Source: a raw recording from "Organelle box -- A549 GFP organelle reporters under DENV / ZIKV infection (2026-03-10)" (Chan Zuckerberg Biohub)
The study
Live human lung adenocarcinoma cells (A549), each well carrying one GFP-tagged organelle marker, were imaged in 3D every 6 hours on a spinning-disk confocal in two uninfected wells, a Dengue-virus well and a Zika-virus well. The collection allows organelles and cell form to be compared across these conditions.

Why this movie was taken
It is one of 16 Dengue fields (well C2) with this marker, not chosen for what it shows. Left: GFP-tagged H2BC21, a chromatin marker, as the archive's maximum projection, which may not span the cells' whole depth; shown reduced in size at gamma 0.7, and the brightest parts can saturate. Right: label-free phase of the same field, one plane. No channel reports which cells are infected. Scale 0.353 µm per pixel. Three frames, at 0, 6 and 12 h after the first; filming began a few hours after virus was added, dose not given. Later frames had no cells in focus and were cut. Cells can move, divide or detach unseen between frames. Contrast is fixed; bleaching, drift and focus are not corrected. Fields of one well may overlap and are not independent replicates.

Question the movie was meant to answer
In a Dengue-exposed well, do the chromatin signal, the nuclei or the shape and number of cells change over 12 h, and if so how?

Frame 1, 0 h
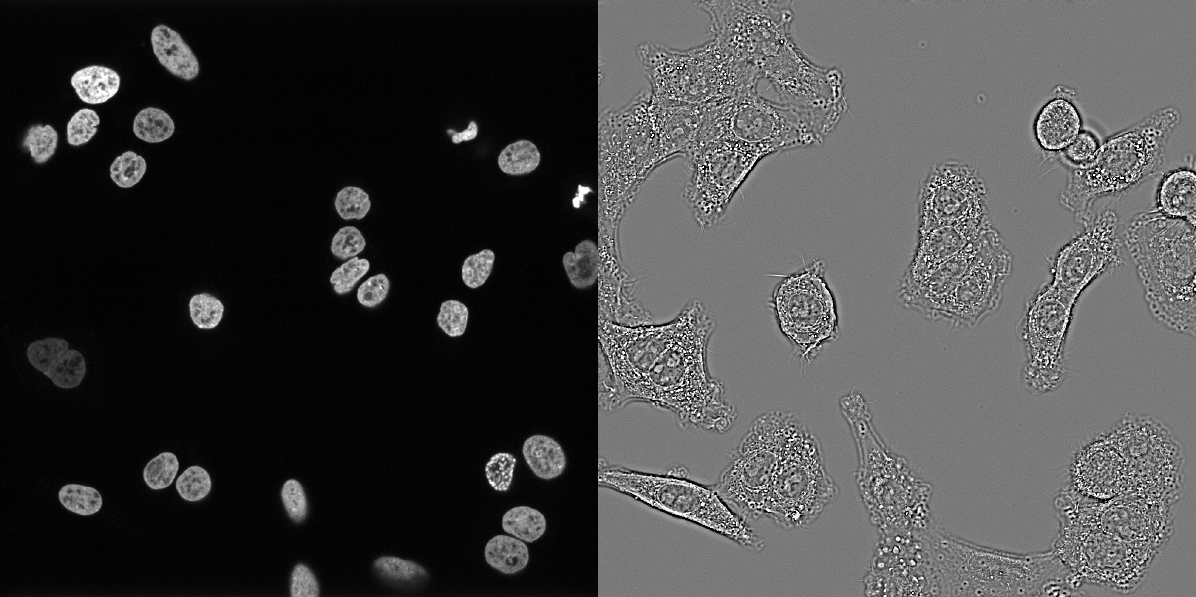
These A549 cells are epithelial tumour cells that spread on the substrate in small islands. Each packs its DNA around histones, and H2BC21-GFP joins those nucleosomes, so the signal maps chromatin density and marks interphase, mitosis or death-related condensation. Dengue is an RNA virus that replicates on ER membranes in the cytoplasm. In other work its capsid and NS5 proteins also enter nuclei, and capsid binds core histones (PMC3164731, PMC3966871). The question is whether exposure alters chromatin, division, shape or survival.

A few hours after virus addition, most cells look healthy and in interphase: they are flat and adherent, with smooth oval nuclei whose chromatin is interrupted by dark holes, largely nucleoli. A few nuclei are notched, which is common in this cancer line. Two rounded cells at the right hold compact, very bright, irregular chromatin, most likely mitotic chromosomes, although the one beside a small round body with only a faint, diffuse signal could instead be dying. In the lower-right island, one small nucleus has chromatin gathered into bright clumps, suggesting prophase or early death. One spread cell holds two dim, abutting nuclei, probably after failed cytokinesis, with low reporter expression. Nothing here identifies infected cells, so this is a baseline rather than a viral effect.

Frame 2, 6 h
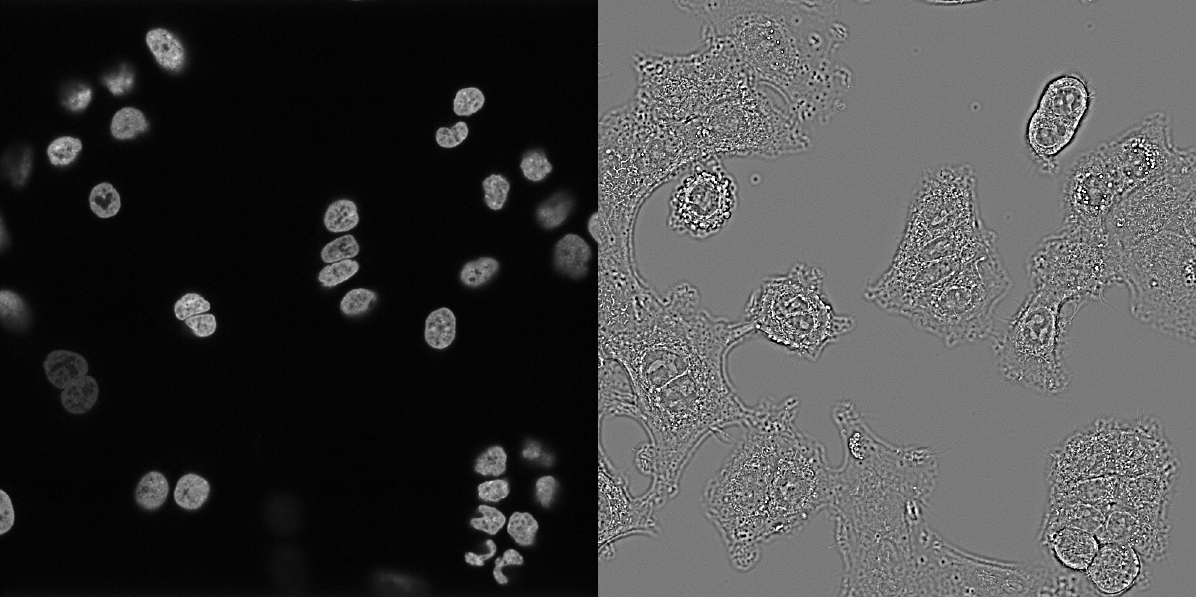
The cells kept cycling through this interval, and several divided. The lower-right island went from four nuclei to eight smaller ones with no debris, which favours prophase over death for the clumped nucleus seen earlier. Its two still-rounded sisters hold small, curved nuclei no brighter than their neighbours', so their chromatin has largely decondensed and they are probably just out of mitosis. The rounded cell at upper right is now a pair with two decondensed nuclei, so it too was probably mitotic, not dying. Beside it, the vesicle-laden cell has been replaced by two smaller nuclei, each ringed by the same vesicles, another likely division. In the upper-left island the brightest nucleus has given way to two out-of-focus ones around its former place, probably daughters. The isolated cell has two abutting nuclei within what looks like one outline, either fresh daughters or another failed cytokinesis.

One cell at the lower edge of the upper-left island has rounded and become granular, yet its chromatin stays open. Its loose central nucleolar holes have become one lobed hole, growing from roughly 11 to 20 µm², as if nucleoli merged. That argues against mitosis or apoptosis; stress or weakened adhesion is possible, but infection cannot be assigned. Blurred or faded nuclei elsewhere reflect focus, not histone loss. So far, Dengue exposure has not visibly stopped division.

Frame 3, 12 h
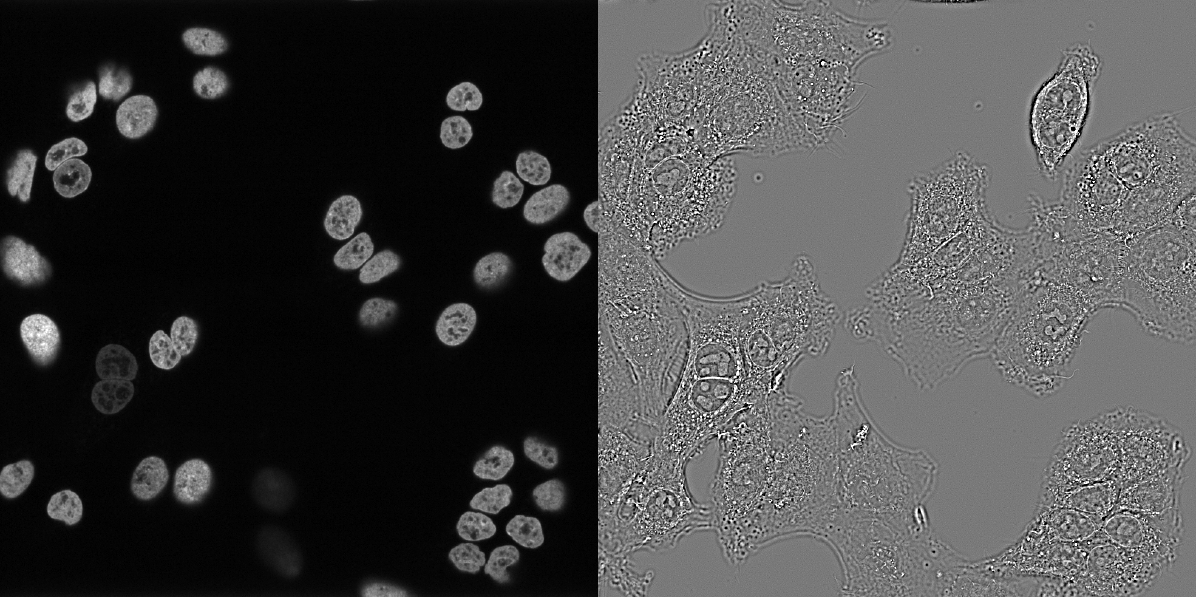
The cells complete earlier divisions, spread and reconnect over this interval. The lower-right island keeps its eight nuclei, and the two newly divided sisters have flattened, their curved nuclei filling out around nucleoli, which confirms successful mitotic exit. The vesicle-laden sisters now lie side by side with a boundary between them. The upper-right pair has stretched into a spindle, still weakly spread, with two nuclei in what looks like one outline.

The rounded, granular cell has apparently flattened back into the upper-left island. Its nucleus spreads from roughly 110 to 190 µm² while keeping a similar lobed hole, filled with nucleolus-like material, and presses against a curved neighbour. Its rounding was therefore probably a reversible adhesion change, not early death. The formerly isolated cell has joined the left island with its nuclei still abutting, which favours binucleation. The central and right islands have also met.

Division probably continued: at the top of the upper-left island, one cell with a large nucleus is replaced by two cells with smaller ones. Nuclei at the far left have moved in from the edge. No mitotic figure is visible, but one snapshot of few cells cannot show arrest. Without pyknosis or obvious cell loss, no Dengue effect is evident by 12 h; infection may be absent here, or still too early to alter nuclei.

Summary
A549 cells package DNA into nucleosomes that carry H2BC21-GFP, so this signal follows chromatin from interphase through mitosis and back. At 0 h most cells were spread, with open chromatin around nucleoli. Two were rounded with compact, probably mitotic chromatin, and one nucleus in the lower-right island was clumped. By 6 h that island had gone from four nuclei to eight, including two rounded sisters with curved but largely decondensed nuclei. The upper-right rounded cell had become a pair of decondensed nuclei, its vesicle-laden neighbour had divided, and the brightest upper-left nucleus had probably done so. The rounded cell at the right edge probably divided too, but crowding there hides its fate. By 12 h the lower-right sisters had flattened, another upper-left cell had probably divided, and neighbouring islands had met. Not every cell divided: the central group kept four nuclei and the lower-left pair kept two. One cell rounded at 6 h with open chromatin and had apparently re-spread by 12 h, suggesting reversible loss of adhesion.

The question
The movie answers this partly. Nuclei rose from roughly 29 to 40 to 42 at 0, 6 and 12 h. Division explains most of this, most clearly in the lower-right island; at least two nuclei at the left came in from the edge. Chromatin changes followed the cell cycle: condensed in a few cells at 0 h, open again at 6 and 12 h. Cells spread and joined, and I saw no pyknotic nuclei or clear cell loss. Dimmed or blurred nuclei are largely out of focus (the faintest pair partly recovered by 12 h), so brightness is not a reliable measure. No effect can be assigned to Dengue: infected cells are unmarked, and this movie shows no uninfected field. In automated counts of companion fields over the same 12 h, nuclei rose about 18 and 46% in two uninfected fields and 23 and 40% in two other Dengue fields, against 41% here, so growth looks ordinary. Twelve hours may also be too early: in infected liver cells, H2A phosphorylation barely changed in the first 12 h and rose by 24 h (PMC3164731).

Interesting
1. All four lower-right cells apparently divided within about 6 h. They may be recent clonal relatives still in cycle synchrony, though several cells elsewhere divided too and chance is possible. Confidence is high for the divisions, low for synchrony. Lineage tracking at 10-minute intervals with a FUCCI reporter would test it.

2. The upper-right pair was still rounded at 6 h and only weakly spread at 12 h, although its nuclei had decondensed by 6 h. The once-isolated cell went from one nucleus to two that stayed abutting. Neither shows a boundary between its nuclei, whereas the vesicle-laden sisters do by 12 h. Both suggest late or failed cytokinesis, which could raise ploidy. Confidence is moderate, because one phase plane can miss a boundary. Membrane and midbody markers would settle it, and more uninfected fields would give the baseline rate.

3. In the cell that rounded at 6 h, a cluster of chromatin voids became one lobed void, from roughly 11 µm² at 0 h to 20 at 6 h and 24 at 12 h, mostly while the nucleus was not enlarging. Merged nucleoli are likely; nucleolar stress or a viral effect is a guess, and large irregular voids also occur in an uninfected field. Confidence is moderate for merging, low for any cause, since its identity is inferred across 6 h gaps. Staining for fibrillarin, nucleolin and Dengue NS3, with frequent imaging, would test this.

